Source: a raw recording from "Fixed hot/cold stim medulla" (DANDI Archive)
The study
The authors image live larval zebrafish while the water flowing past is warmed and cooled, and ask how medulla neurons represent hot and cold.

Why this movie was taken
It is one of many planes recorded one after another, each during its own run of the same temperature sequence; it was not chosen for what it shows. Fish 73, 6 days post fertilisation, nac -/-, Elavl3-H2B:GCaMP6s; plane index 10, aimed at the medulla, but neighbouring regions may be in the field. The indicator is in neuronal nuclei: each small spot is a nucleus, brighter when its neuron is active. One grey panel, 0-1068 s, 171 frames, each a 6.3 s average of 15 raw frames, so faster changes are blurred. Pixels 0.893 µm. Approximate water temperature (°C): 24.8 until 37 s; 20.6 at 84 s; 24.2 at 112 s; 28.5 at 165 s; 32.0 at 226 s; near 31.4 to 313 s; 20.6 at 423 s; 19.1 at 502 s; 24.2 at 554 s; 25.3 at 632 s; 30.2 at 666 s; near 30.8 to 741 s; 26.0 at 817 s; 24.5 at 877 s; 20.5 at 924 s; 19.2 at 975 s; 26.9 at 1016 s; 25.9 at 1055 s; 27.7 at 1068 s. Smoothed, fixed contrast, no motion or bleaching correction; speckle is photon noise, the focal plane can drift, and orientation may be rotated or mirrored.

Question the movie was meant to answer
Does the fluorescence of nuclei in this plane change with water temperature, and if so where and when?

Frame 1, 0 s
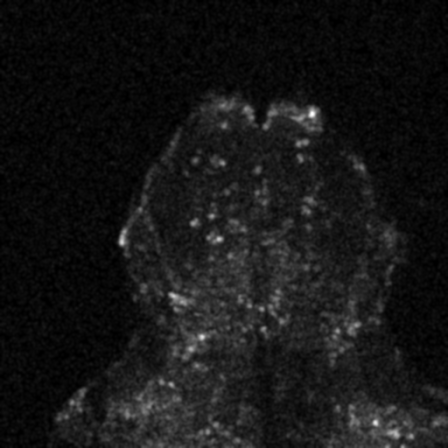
A six-day-old zebrafish larva cannot hold its body temperature apart from that of the water, so it has to sense temperature and swim toward comfortable water. In larval zebrafish, other work shows trigeminal sensory neurons carrying heat signals into the hindbrain, where circuits turn them into signals for absolute level or rate of change and then into swim and turn commands; body-wall afferents probably contribute too. Here the flow will swing twice between about 19-20 and 31-32 °C, testing whether neurons prefer heat, cold or the change itself.

Neurons carry GCaMP6s fused to histone H2B, so calcium rises reach the reporter slowly in the nucleus and fade over seconds. The nac mutation removes skin melanophores, opening the brain to imaging.

At 0 s the larva is in steady water near 24.8 °C. Scattered bright nuclei lie on both sides of the midline. The rounded region, with large dark areas of neuropil at its sides, is probably the caudal medulla, because in another fish the same end tapers into a cord-like midline; the narrowing and the broad tissue beyond it would then be more rostral hindbrain. The thin outlines are probably tissue surface or skin. One frame cannot separate active neurons from strongly expressing ones, so this is the baseline for comparison.

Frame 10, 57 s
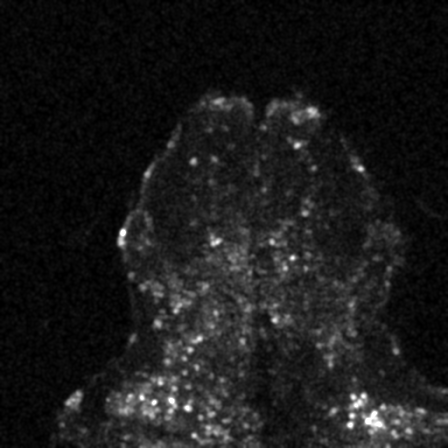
As the water starts to cool after 37 s, neurons on both sides of the midline become more active. The strongest change is in the broad tissue beyond the narrowing: its brightness is barely raised at 38 s but is up by about half on both sides at 57 s, when the water is near 23 °C, and many separate nuclei stand out there. Smaller rises appear beside the narrowing and near the midline on its rounded side, while most nuclei farther into the rounded region stay dim. The same tissue brightens at the same point of cooling in three neighbouring planes of this fish and in two other larvae, so a neural response is much likelier than chance drift. Such early, bilateral recruitment fits cells driven by falling temperature rather than by cold itself, though one ramp cannot separate these, and arousal or flow changes could also contribute. The H2B reporter lags, so firing probably rose before the nuclei did.

The set of visible nuclei had already changed before cooling: by 13 s some had vanished and others appeared, probably because the plane settled, so 13-25 s is the better baseline. Smaller drift continues, since a spot on the tissue edge also brightened.

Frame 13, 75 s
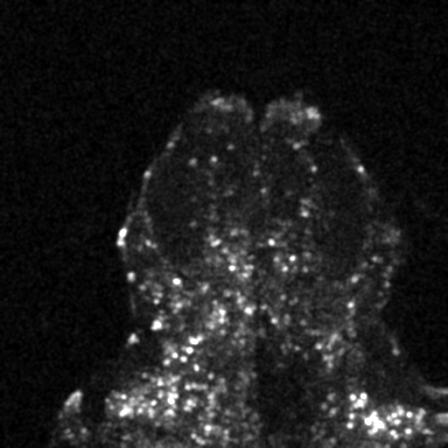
Neurons keep being recruited as the water cools from about 23 to 21.5 °C. The broad tissue is the clearest case: on both sides its brightness climbs without a break to about twice its pre-cooling level by 75 s, and neighbouring planes of the same fish reach their peak within a few seconds of this time. Beside the narrowing, a short oblique row of nuclei on one side, bordering the broad tissue, holds its positions and brightens step by step through 63, 69 and 75 s, as expected if ongoing firing keeps loading the slow nuclear reporter. Matching tissue across the midline gains less, so the response may be asymmetric or the plane tilted.

Part of the detail is drift. Some nuclei that were bright at 57 s fade while neighbours emerge, spots on the tissue edge brighten, and the brain slides about 1 µm along its axis during the cooling. Near the midline, diffuse signal resolves into sharp nuclei by 69-75 s, which could be activity or a new depth. Drift can exchange one nucleus for another, but it would not by itself double the brightness of whole regions at several depths. Rewarming after 84 s will show whether the row falls with temperature reversal.

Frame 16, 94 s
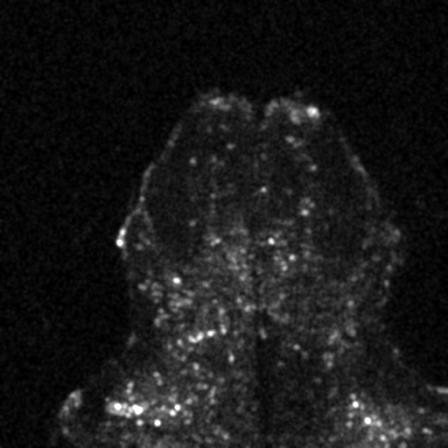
Cooling-driven activity begins to subside as the water turns from 20.6 °C toward about 22 °C. The broad tissue is brightest at 75-82 s, then loses roughly half of its gain on one side and more on the other by 94 s, as expected if neurons stop firing and their slow nuclear calcium signal decays. Neighbouring planes of the same fish fall over the same seconds, which supports a real end to the response.

For single cells the test is less clean, because the brain also slides back by about a third of a micrometre per frame. Bright spots on the tissue edge, probably not neurons, fade with the nuclei, and new nuclei appear near the midline.

The oblique row splits: its outer nuclei dim, while an inner pair persists and joins newly visible nuclei in an arc toward the midline. The row therefore does not fall as one unit on reversal. A nucleus lateral to it stays bright, so the fading is not uniform. Cells that outlast the reversal could follow cold itself rather than its rate, or could be slow to clear.

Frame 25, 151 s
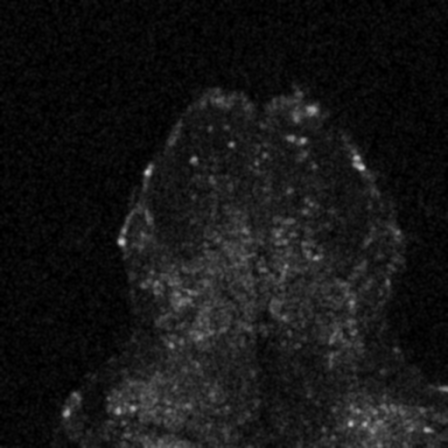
Neurons active during cooling fall silent as the water warms from about 22 to 24.4 °C. The broad tissue returns to its pre-cooling brightness on both sides by 107-113 s, slowly enough for nuclear calcium to clear after firing drops. The oblique row dims by 101 s, when its midline end briefly stands out as a short column, and is nearly lost by 113 s.

Later changes are smaller and mixed. Part of the arc reappears at 126 s, a few nuclei in the broad tissue re-emerge at 132-138 s, and both soften into diffuse signal by 151 s, near 27 °C. Spots on the skin edge also change, some brightening as others dim, while several nuclei in the rounded region persist, suggesting tilted displacement.

One nucleus behaves differently. On the side opposite the row, lateral to the midline on the rounded side of the narrowing, it roughly doubles by 131 s and stays raised to 151 s. It rose while the water was still near 24.4 °C, so it could be responding to the end of cold or entering the plane; it is only a first candidate for a warm-driven cell.

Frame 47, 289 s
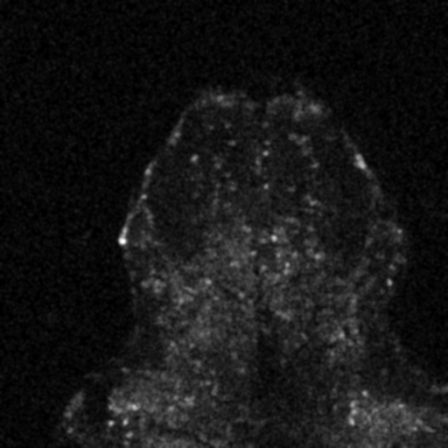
A small group of neurons answers each step of warming as the water climbs from about 27 to 32 °C. Two touching nuclei on the side opposite the row, lateral to the midline on the rounded side of the narrowing, brighten three- to fourfold by 170 s as the water passes 28 °C. They fall back at 195-207 s while temperature pauses near 29 °C, flare again at 214-219 s with the next rise, brighten once more at 232 s, and are dark by 245 s in the hottest water. Rising again at the same positions and switching off while it is still hot is what a warming-rate signal predicts and drift does not. A neighbouring plane holds a nucleus at the same place with the same two bursts. An adjacent nucleus peaks at 188 s and fades slowly, so it may report heat level and adapt.

A nucleus nearer the midline is bright at 182-207 s, dark at 232 s and bright again at 245-264 s, so it follows no simple thermal variable.

Other activity is brief: nuclei on both sides of the broad tissue flare at 195 s, a tight group beside the narrowing at 214-226 s, and many nuclei around the midline together at 232 s. The last coincides with a change in image match, so a swim attempt is likely. Skin spots change too, but the plane as a whole does not brighten.

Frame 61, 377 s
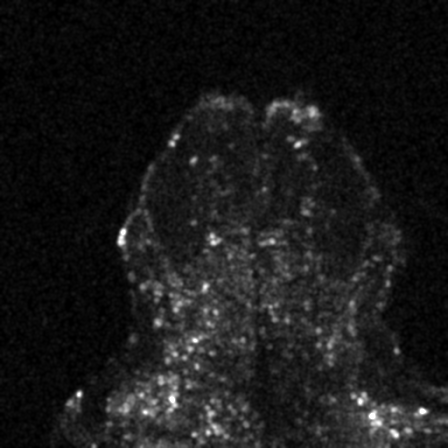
Neurons beside the narrowing and in the broad tissue become more active as the water falls from about 31 to 25 °C. More nuclei stand out by 346 s, and by 377 s the broad tissue is more than a third brighter on both sides. An oblique row bordering it, apparently the one seen in the first cooling, has doubled in brightness. Neighbouring planes of the same fish brighten in the same part of the ramp. Because the water is only back near its starting temperature, falling temperature explains this better than cold itself. Yet three or four nuclei near the row were already bright at 302 s, on the hot plateau, so some recruitment there has another cause.

Farther into the rounded region, a compact cluster beside the midline emerges from 346 s and brightens to 377 s. Meanwhile midline nuclei nearer its tip fade, diffuse tissue sharpens into nuclei and skin spots change. The imaged depth is shifting too: the picture grows steadily less like the hot plateau and more like a neighbouring plane as the water cools. This makes single new nuclei, such as the cluster, hard to interpret, but does not explain the rise of whole regions at several depths.

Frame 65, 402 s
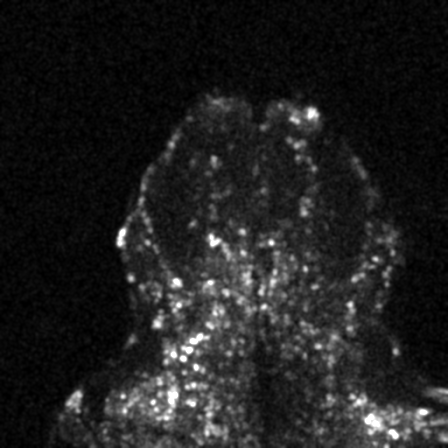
The neurons of the oblique row are firing more and more as the water cools from about 25 to 22.7 °C. Five or six nuclei there hold their positions and brighten step by step from 377 to 396 s, to about three times their warm level, and stay very bright at 402 s, as expected if sustained firing loads the slow nuclear reporter. No equally bright row appears across the midline. The broad tissue climbs on both sides to about twice its warm level. Both could follow falling temperature or increasing cold.

A second, faster change comes later. Short columns of nuclei flanking the midline on the rounded side of the narrowing stand out at 396 s, jumping about fourfold within one frame, and many more nuclei around them brighten on both sides by 402 s. The first of these stay at fixed positions, so synchronous firing is likely, perhaps with arousal or a swim attempt. In other larvae a medial stripe of hindbrain neurons fires in time with swimming (PMC6134141), which fits their place. Still, skin spots near the rounded tip fade and other edges sharpen simultaneously, so displacement probably contributes to the wider change.

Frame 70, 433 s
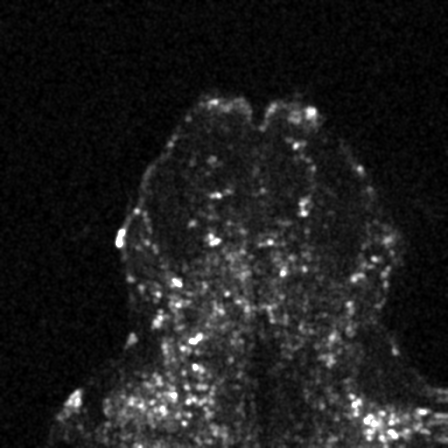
Activity over much of the plane peaks near 408 s and then declines while the water is still cold. The broad tissue reaches about two and a half times its warm level at 408 s and has lost nearly half of that gain by 433 s, on both sides. Nuclei flanking the midline dim even faster, by 415 s. Cooling slows only at about 423 s, so the fall starts slightly early for a pure rate signal; adaptation probably contributes. In neighbouring planes and other larvae activity also peaks between about 400 and 430 s, so this time course belongs largely to the brain and not to one depth.

The oblique row's outer nuclei fade at 415-421 s, near 21 °C, but its inner pair stays very bright through 433 s. The same split followed the first cooling, so rewarming is not needed to cause it. The transient cells could be adapting or following the cooling rate, and the pair could be following cold itself.

The edge of the rounded tip sharpens while part of the inner skin outline fades, so some fading comes from drift. The very sharp midline peak, lasting only two or three frames, probably adds a brief burst of firing to the slower cooling response.

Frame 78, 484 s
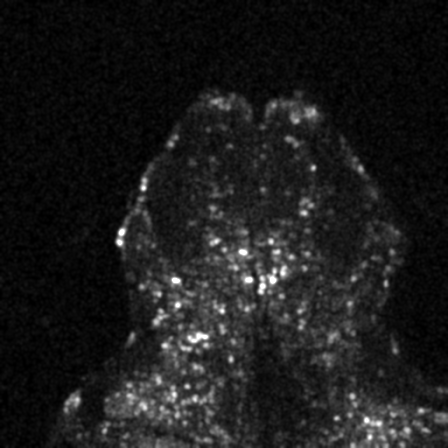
Neurons of the oblique row stay active as cooling slows from about 20.3 to 19.4 °C, while the broad tissue grows quieter. Around the row's bright pair, more nuclei emerge at 452-459 s and remain to 484 s, which weakens the idea that the row follows cooling rate and fits a signal for cold itself. However, some of these nuclei lie in new positions, and nuclei in the rounded region fade as the inner skin outline weakens, so slow displacement probably contributes. The broad tissue falls steadily on both sides, losing about half of the gain it still had at 433 s, which counts against sustained cold coding in most of its cells.

The sharper events are near the midline on the rounded side of the narrowing. A small set of nuclei flares at 446 s, fades by 459 s, and flares again, more strongly and with six or more nuclei on both sides, at 484 s. The row and other neighbours barely change, and the nuclei are mostly those that jumped at 396 s. Repeated flares at fixed positions make synchronous firing likelier than displacement. Temperature is nearly steady, so swim attempts, arousal or spontaneous bursts are likelier than a direct thermal response.

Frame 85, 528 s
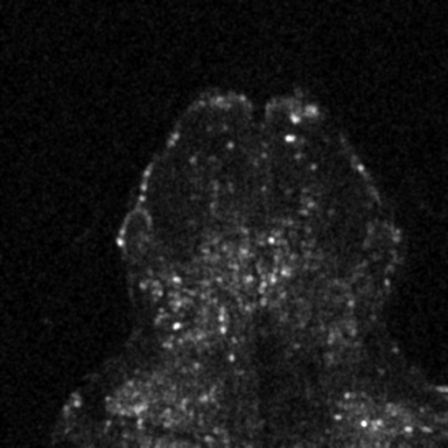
The oblique row's neurons fall silent as rewarming begins. Its nuclei stay bright through 503 s, near the coldest water, dim by 515 s at about 20.4 °C and are almost lost by 528 s at about 21.7 °C. Firing that tracks cold, then stops on warming, fits this, and the nuclear decay is plausibly slow.

As the row fades, a short column of three or four nuclei beside its midline end becomes conspicuous by 515 s and persists to 528 s. Most of these nuclei were already bright during the cold, at 465-503 s, and only one clearly appears now. They are therefore better read as cold-phase cells that outlast the row than as neurons driven by the turn to warming.

The midline nuclei do not settle after 484 s: they dim by 496 s but flare again, more weakly, at 503 s and at 515-521 s. Repetition at the same positions, through both the cold and its end, points to recurrent bursts, probably swim-related, with no fixed relation to temperature.

Displacement remains a rival for single cells: the broad tissue blurs on both sides and skin spots beside the narrowing fade over the same seconds, while a nucleus in the rounded region emerges by 521 s.

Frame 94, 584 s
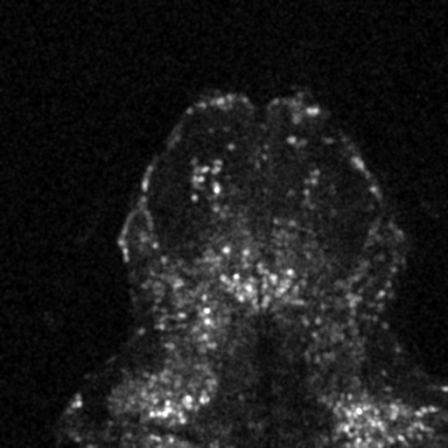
The larva probably makes a struggle late in this interval, and many neurons fire with it. First comes a quiet phase: as the water warms from about 21.7 to 24.4 °C, nuclei dim on both sides from 528 to 565 s, as expected if cold-driven firing has stopped. The column beside the row is gone by 547 s. One nucleus lateral to it stays bright through 553 s, then fades.

At 578 s nuclei smear along the body axis and the brain jumps about 1.4 µm, consistent with movement during that average; the midline tissue is already over 60% brighter. By 584 s nuclei are sharp again and bright in the midline cluster on the rounded side of the narrowing, in the broad tissue on both sides, and in a group within the rounded region that is stronger on one side. Temperature is almost steady near 24.7 °C, so swim-related firing or arousal explains this better than heat. In other larvae, medial hindbrain neurons fire in time with swimming (PMC6134141). Two neighbouring planes show a similar burst within one frame of this time, so an unrecorded disturbance in the run may have startled the fish. The dark midline space and inner skin outlines also changed, so movement probably brought some other nuclei into the plane.

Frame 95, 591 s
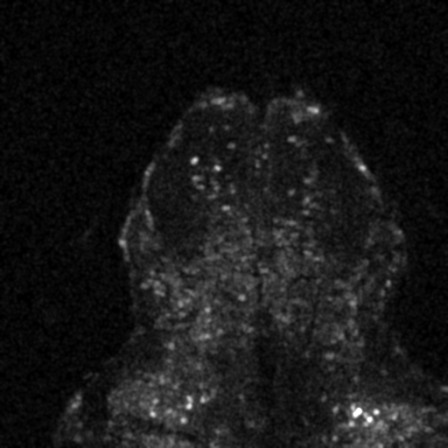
Neurons fall quiet after the struggle, while the brain slides back through the plane, so this abrupt dimming has two causes. In the broad tissue on both sides and in the group within the rounded region, many of the nuclei that flared remain visible at the same places, but most of their extra brightness is gone within one 6.3 s step. Dimming in place at this pace fits nuclear calcium clearing after a burst, with a half-time of roughly three to four seconds.

The midline cluster on the rounded side of the narrowing is almost completely lost in the same step, as is the column of bright nuclei beside it, leaving only about a tenth of the extra signal. That is faster than their neighbours fade. Different tissue appears where the cluster was, crossed by thin dark lines that could be vessels, and the skin outlines soften. Most of the jump made at 578 s is also reversed. Displacement therefore probably removed the last of the cluster's signal.

A few nuclei in the broad tissue stay bright on one side and a tight group stands out on the other; these may still be active. Water stays near 25 °C, so temperature does not explain the change.

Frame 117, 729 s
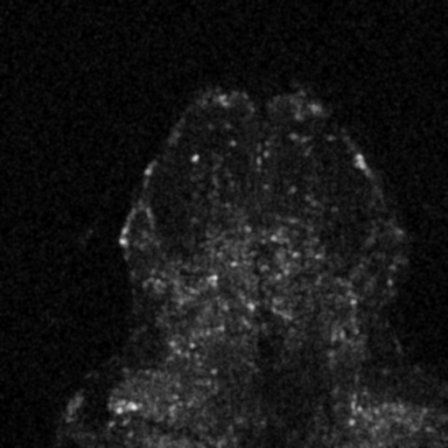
Neurons settle after the struggle, and then the warming-driven group fires again. From 591 to 635 s, near 25 °C, most bright nuclei in the broad tissue fade. As the water passes about 28 °C, the two touching nuclei that flared in the first heating, on the side opposite the row, light up at the same place: they are clear at 653 s, peak at 666 s as the rise ends, hold to 678 s and have largely faded by 685 s on the hot plateau. The nucleus beside them lags, peaking at 685 s and fading only slowly to 729 s. The repeat of this pairing makes it the plane's best warm response: a transient signal tied to rising temperature next to a more sustained, adapting one. A nucleus at the same site in a neighbouring plane also fires at 660-678 s.

Several nuclei in line near the oblique row brighten at 660 s for a single frame, so this is a flicker, perhaps a movement-related burst, and not a lasting response.

Near the midline beside the narrowing, one nucleus is stronger at 704-729 s than at 685 s, while another flashes only at 729 s; neither shows convincing sustained firing. A nucleus in the rounded region vanishes at 660 s and returns while skin spots change, so the plane is still shifting.

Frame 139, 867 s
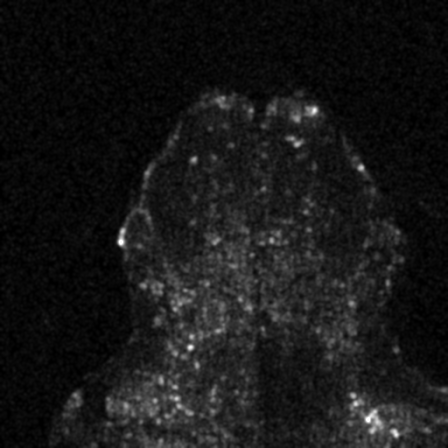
Neurons in the broad tissue probably respond to falling temperature again: as the water cools from about 31 to 27 °C, nuclei there change modestly until 773 s, then many stand out on both sides by 798 s, still well above the coldest water. The response is modest, about a quarter above the hot plateau, and lasts to 836 s. It drops on both sides by 848-854 s, as cooling slows between 26 and 24.5 °C, and partly recovers by 867 s. A decline while the water is still getting colder fits a rate signal or adaptation better than a cold-level signal.

In the oblique row, several nuclei were already visible at 729-754 s, and the row strengthens to 829 s. One inner nucleus flares at 842 s and is much dimmer by 867 s, while its neighbour stays bright, so the row does not act as one unit.

Lateral to the midline, beside the narrowing, another nucleus strengthens from about 785 s, is bright at 798-829 s and fades by 848 s, following the broad tissue. The warm-driven nuclei seen in the last heating stay dim here. Skin spots also disappear and return, so displacement still contributes, especially around 798 s.

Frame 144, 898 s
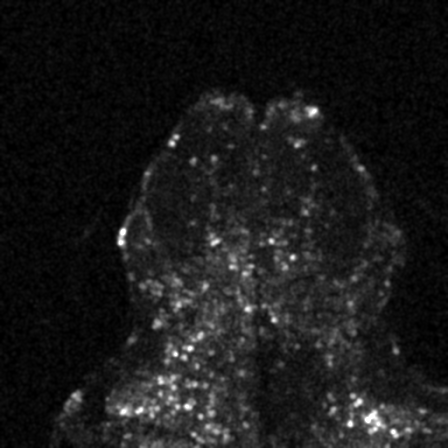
Neurons are recruited again as cooling resumes, from about 24.7 to 22.7 °C. In the oblique row, several nuclei already stand out at 873 s, before the water has cooled much further. The inner ones dim by 886 s, but a central group holds its place and is bright again at 892-898 s. This mix of a brief flare and sustained firing suggests that temperature is not the row's only drive.

Broad-tissue nuclei rise more steadily: from 873 to 898 s the tissue gains nearly half again in brightness on the row's side and about a third opposite, where the compact group gains neighbours. Renewed activity with renewed cooling fits a rate signal, though a colder level would also explain it. Neighbouring planes of this fish brighten in the same part of the ramp, as they did in the earlier coolings.

Nuclei flanking the midline on the rounded side of the narrowing emerge from 886 s and strengthen on both sides by 898 s, at a similar stage to the recruitment before 402 s. A skin pair near the rounded tip brightens and diffuse tissue resolves into nuclei simultaneously, so repeatable thermal displacement probably adds to what is seen there.

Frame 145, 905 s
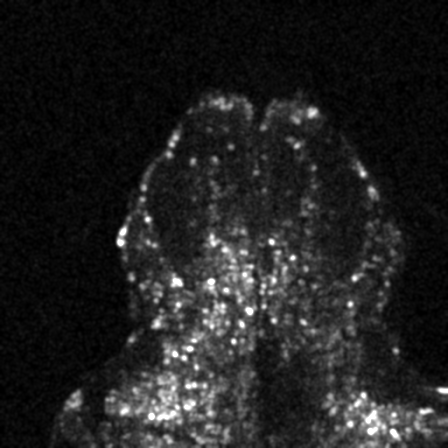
Many neurons around the midline, on the rounded side of the narrowing and beside it, fire together as the water cools from about 22.7 to 22.1 °C, although part of this sudden brightening is probably new tissue entering the plane. Within one step the midline tissue brightens by nearly 80% and the broad tissue by about half on both sides. Some nuclei brighten in place, including the small midline set that flared at 446 and 484 s, as recruitment predicts. Others appear where no distinct nucleus was seen. Skin spots brighten along both flanks and the inner skin outline sharpens, which neuronal firing would not explain.

Most of the row's central nuclei keep their positions and gain only a little, and nuclei in the rounded region barely change. The brain moves less than half a micrometre in this step, too little sideways to explain so wide a rise, though a change of depth could add to it.

A similar broad flare came at 402-408 s, also near 22 °C on cooling. Taken with the midline bursts in steady cold, this looks like a brief, probably swim-related burst riding on the cooling response. A cold-triggered movement could repeat at this temperature in each cycle.

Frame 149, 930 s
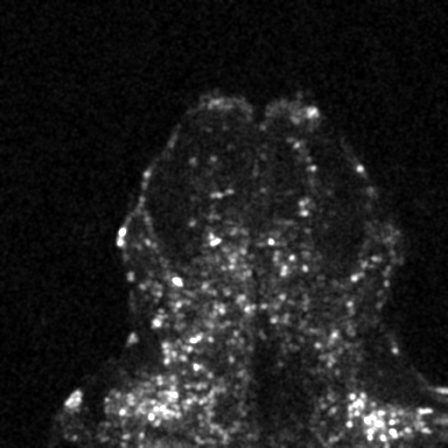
Neurons around the midline, on the rounded side of the narrowing, reach their peak at 911 s and then fall off while the water is still cooling, from about 22.1 to 20.3 °C. They dim by 917 s near 21 °C and are mostly lost as distinct nuclei by 930 s. The flare in the previous cooling ended at a similar temperature. This fits a brief burst that clears from nuclei, but a repeated thermal shift of the brain contributes: a skin spot disappears by 924 s as the inner skin outline becomes continuous, and nuclei in the rounded region emerge on both sides. Two nuclei flanking the midline deeper in the rounded region keep their brightness, so any displacement is tilted.

The oblique row splits again. Its central nuclei dim from 917 s, while two neighbours stand out through 930 s, so the row does not uniformly report cold.

The broad tissue peaks at 911-917 s, at over two and a half times its warm level, then declines on both sides while cooling continues. The side opposite the row holds on slightly longer, because several nuclei of its compact group are still rising at 924-930 s; these few are the better candidates for cold level or accumulated cooling. An early decline in most cells favours adaptation or a signal for cooling rate.

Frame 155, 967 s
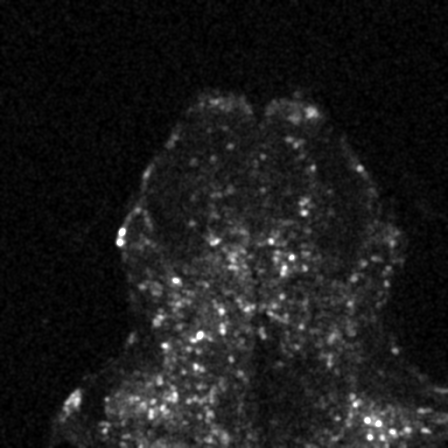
Most neurons in the broad tissue grow quieter on both sides as cooling slows from about 20.3 to 19.3 °C, repeating what they did near the end of the previous cooling. Brightness falls steadily from more than twice the warm level to about one and a half times it by 967 s. The compact group opposite the row thins gradually to a handful of bright nuclei. A cooling-rate signal or adaptation fits most of these cells, and sustained cold firing fits only the few that remain. Neighbouring planes decline over the same period, though not all at the same speed, so drift is not the main cause.

The oblique row's inner pair does the opposite: it brightens, most clearly by 949 s, and stays bright to 967 s while several outer neighbours fade. A similar pair outlasted the others in the previous cold phase, so these are now the plane's best candidates for cold itself.

Displacement still competes. Nuclei in the rounded region, a lateral skin spot and part of the inner skin outline fade, while a thin oblique structure and new nuclei appear near the midline from 949-955 s. Two nuclei flanking the midline deeper in the rounded region hold steady, so the shift is probably tilted.

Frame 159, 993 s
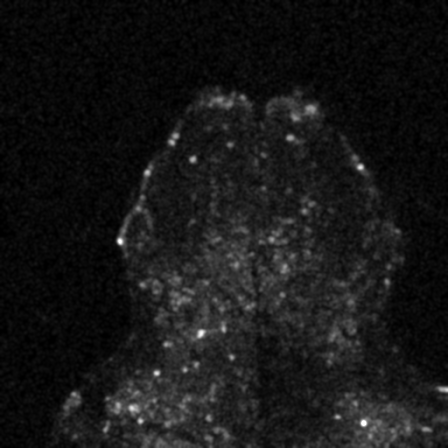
Rewarming silences many cold-phase neurons again. Little changes by 974 s, near the coldest water. As warming begins, nuclei in the broad tissue on the row's side lose brightness by 980 s. The compact group opposite holds until then but is mostly gone by 986 s, near 21 °C. Both sides are back at their warm brightness by 993 s, at about 22.5 °C. Nuclei flanking the midline fade in place over the same time, a gradual loss that fits nuclear calcium clearing after firing stops. The same quick return followed the first cooling, and neighbouring planes repeat it here.

The oblique row's inner nuclei split: one fades by 986 s, while the other is only modestly dimmer at 993 s, so it could be recovering slowly from cold-driven firing.

The short column beside the row's midline end is already bright before rewarming and then fades by 993 s, so its cells belong to the cold phase, as in the previous cycle.

Displacement must contribute: one of two flank skin spots nearly vanishes, skin spots near the rounded tip and a nucleus in the rounded region emerge by 993 s, and a few new nuclei appear at the edge of the broad tissue from 986 s.

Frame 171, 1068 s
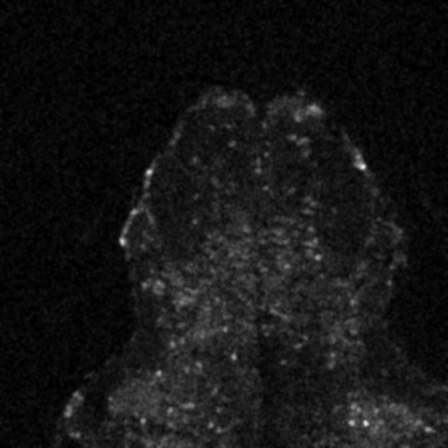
Most cold-phase neurons have fallen silent as the water passes about 25 °C, and the small warm-driven group answers a third time. The oblique row's remaining bright nucleus has mostly faded by 1005 s, when single nuclei flash on the rounded side of it and across the midline. By 1018 s, near 27 °C, most of the plane is quiet.

Three or four nuclei on the side opposite the row, on the rounded side of the narrowing, then stand out at 1030 s and weaken by 1061 s as the water slips back toward 26 °C. They are the pair and neighbour that fired in both earlier heatings. The pair is weaker now, at a lower peak temperature, and the neighbour again stays bright longer. Their repeat at fixed positions makes a warm-driven population convincing, though it is only a few cells. They did not fire when the water merely returned from cold to about 24 °C.

In the broad tissue, a few nuclei brighten by 1037-1043 s while the water slips back. On the row's side they fade by 1068 s as warming resumes, but a few opposite stay bright. Such a small cooling is weak evidence for a rate signal. A flank skin spot fades and returns, and a nucleus in the rounded region reappears only around 1055 s, so displacement persists.

